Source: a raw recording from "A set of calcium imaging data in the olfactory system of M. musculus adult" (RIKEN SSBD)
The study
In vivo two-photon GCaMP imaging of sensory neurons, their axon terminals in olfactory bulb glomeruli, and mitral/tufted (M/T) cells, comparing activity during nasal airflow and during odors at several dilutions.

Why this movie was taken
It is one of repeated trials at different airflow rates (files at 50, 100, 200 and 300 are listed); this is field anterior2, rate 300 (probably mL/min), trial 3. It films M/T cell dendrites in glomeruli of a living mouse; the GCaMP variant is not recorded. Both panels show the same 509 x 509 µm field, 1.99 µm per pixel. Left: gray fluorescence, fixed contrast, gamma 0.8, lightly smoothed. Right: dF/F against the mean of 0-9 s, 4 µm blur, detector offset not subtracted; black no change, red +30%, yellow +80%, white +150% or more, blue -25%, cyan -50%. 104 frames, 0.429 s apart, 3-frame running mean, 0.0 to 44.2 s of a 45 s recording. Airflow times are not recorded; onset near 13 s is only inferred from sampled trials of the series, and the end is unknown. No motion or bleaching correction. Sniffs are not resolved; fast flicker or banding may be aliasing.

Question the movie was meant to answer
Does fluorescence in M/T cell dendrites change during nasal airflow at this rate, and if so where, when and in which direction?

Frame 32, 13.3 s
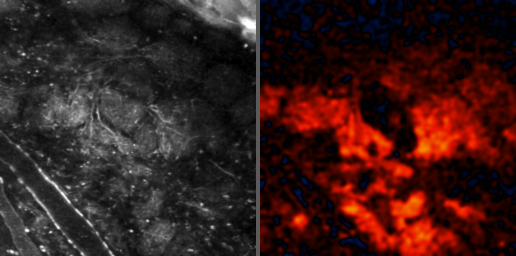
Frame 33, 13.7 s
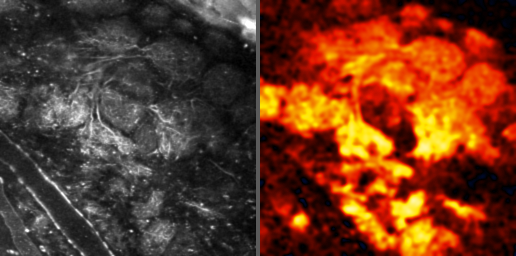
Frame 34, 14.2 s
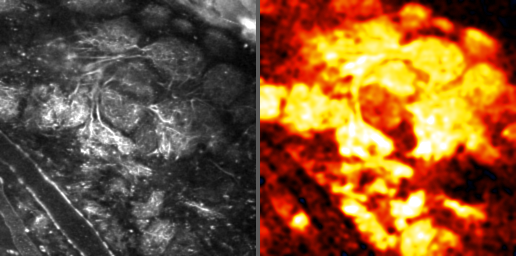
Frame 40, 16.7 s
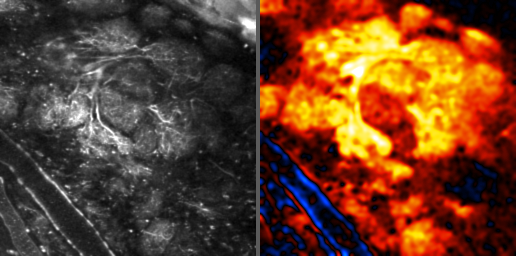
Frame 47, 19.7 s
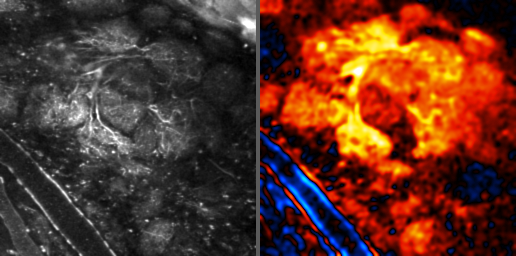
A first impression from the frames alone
The upper probable soma seems quiet during the main response and active only after it. Frames: between about 16 and 24 s a small dark hole lies at or right beside the place where the upper body later lights up, although the adjoining trunk is among the strongest signals. The body rises from about 10% to 55% at 25.7 s, after the trunk has returned to baseline, reaches about 100% near 28.7 s, and is down to about 15% by 35.2 s. This is more than a late peak: the cell seems to miss the main excitation. Established: OFF responses occur in olfactory bulb juxtaglomerular cells during odors. Inference: it may be inhibited during airflow and rebound, receive input from a delayed circuit, or be a slowly signalling non-neuronal cell.

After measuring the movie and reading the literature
A cell that lights up when airflow stops
In a mouse's smell centre, one small cell stays near its resting brightness while air flows through the nose and most of its neighbours light up, then more than doubles in brightness as they switch off, in all five repeats at the two higher flow rates and only faintly at the lower one.

Untested first: flow duration never varied and its timing is not recorded, so an OFF response cannot be separated from a fixed delay of about 11 s. Cell type and inhibition were not measured directly. The evidence is one cell in one mouse.

When air flows through the nose, dendrites and most glomeruli here brighten. One small body beside the thick trunk does so very little. It is about 16 by 10 um, soma-sized, and visible at rest. The first reader's dark hole is this same body: the darkest dF/F pixel is its resting brightness peak, and the later signal is centred 2 pixels away within it. Part of the darkness is display, because a bright resting cell gives a small dF/F.

As the trunk shuts off at 24.0-24.5 s the body starts to rise (23.8-24.5 s) and peaks at 27.0-28.7 s, in 6 of 6 trials. The peak is large in 5 of 6: +145% here, +188, +167, +143 and +127% in the others at rates 300 and 200. At rate 100 it is +41%, less than the early signal. In a field-wide search at 26-30.5 s, averaged over those five trials, it is the only strong after-brightening spot (110 units; next 14, beside a vessel). A second, lower body also peaks after the response, at about 25 s, but it is strongly active during flow as well. The three-frame mean blurs onset by about 0.4 s and cannot make a peak 4 s later; the raw-panel trace without dF/F or spatial averaging across trials shows it too. Movement is at most 0.6 pixel.

Is the cell inhibited, or only undriven? Against inhibition: uncorrected signal is below rest in only 2 of 6 trials, by about 1 unit; there is an early rise of 31-64%, which may be bleed-through or a small response; and another bright point dimmed similarly. For it: the body gains less than every dark spot measured, in 6 of 6 trials, and even a low bleed-through estimate puts it 3-16 units below rest. I judge suppression about even.

The best reading is a juxtaglomerular or superficial tufted neuron that is poorly driven, possibly inhibited, during airflow and active on its release. An astrocyte is less likely but not excluded.

The kind is known: in mouse juxtaglomerular cells during odors, 3% of responders were OFF and 12% inhibited, with rebound firing in 4 of 7 (PMC3578271). Superficial tufted vasopressin cells in rat slices are mainly inhibited by nerve input. What remains new is one case with airflow as the stated stimulus in M/T-labelled tissue. I did not find it in print; the source paper could not be read.

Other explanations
1. No inhibition: merely undriven in flow, then excited by a delayed or disinhibitory circuit (about 20%). For: raw dip absent in 4 of 6 trials. Against: dark-spot correction.
2. Fixed delay of about 11 s after onset, in any cell type. Not excluded, because the response duration is the same in all six trials. The trunk shut-off coincidence only suggests offset.
3. Astrocyte or other slow non-neuronal cell (about 10%). For: about 4 s rise to peak, several seconds' decay. Against: record describes M/T imaging and onset repeats within 0.7 s. Identity untested.
4. Focus or movement (<5%). Against: same place at rest, <=0.6 px in-plane, late static-area correlation 0.97. Caution: the same correlation falls to 0.64 in the vessel area during stimulation, so movement then may affect the dip, not the late peak.
5. Neighbouring unlabelled structure as the hole (<5%). Against: same pixels as the resting body.
6. Vessel absorption (<2%): cannot explain a later more than twofold rise in one cell.

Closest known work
Nearest: PMC3578271 (opened), mouse juxtaglomerular cells in vivo. Same: OFF cells whose latency follows odor duration (Fig 4A), and INHIBITED, continuously active cells, 4 of 7 with rebound firing (Fig 4C); 3% OFF and 12% inhibited of 1073 responding cells. Differs: odors, usually 2 s, synthetic dyes in mixed cells. Left as new: one such cell in M/T-labelled tissue with nasal airflow as the stated stimulus.
PMC6620393 (opened at passages), rat slices: vasopressin superficial tufted cells mainly inhibited by nerve stimulation, 9 of 23 with rebound spiking after hyperpolarisation. Differs: slice, no airflow.
PMC8059884 (opened at passages): suppressive M/T calcium responses nearly always accompany suppressed glutamate. Differs: odor; I saw no matching post-stimulus soma in those passages.
PMC3027679 (not opened, abstract): flow rate shapes rat M/T odor responses.

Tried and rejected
Focus shift, drift, saturation and a neighbouring dark structure were rejected for the late peak. My first claim that this is the only strong after-brightening spot was too wide: its window (26-30.5 s) missed the lower body, which peaks at 24.9-25.3 s and exceeds its own earlier maximum in 4 of 6 trials. That body also responds strongly during flow, unlike the upper one. Loss of contrast was rejected as proof of suppression, because an unresponsive bright point loses contrast too; in the 200/300 trials 3-6% of bright points had an equal or lower ratio, including the body itself. No dose curve is claimed: 300 and 200 are close (+145 to +188% against +127 to +143%), and rate 100 is one trial.

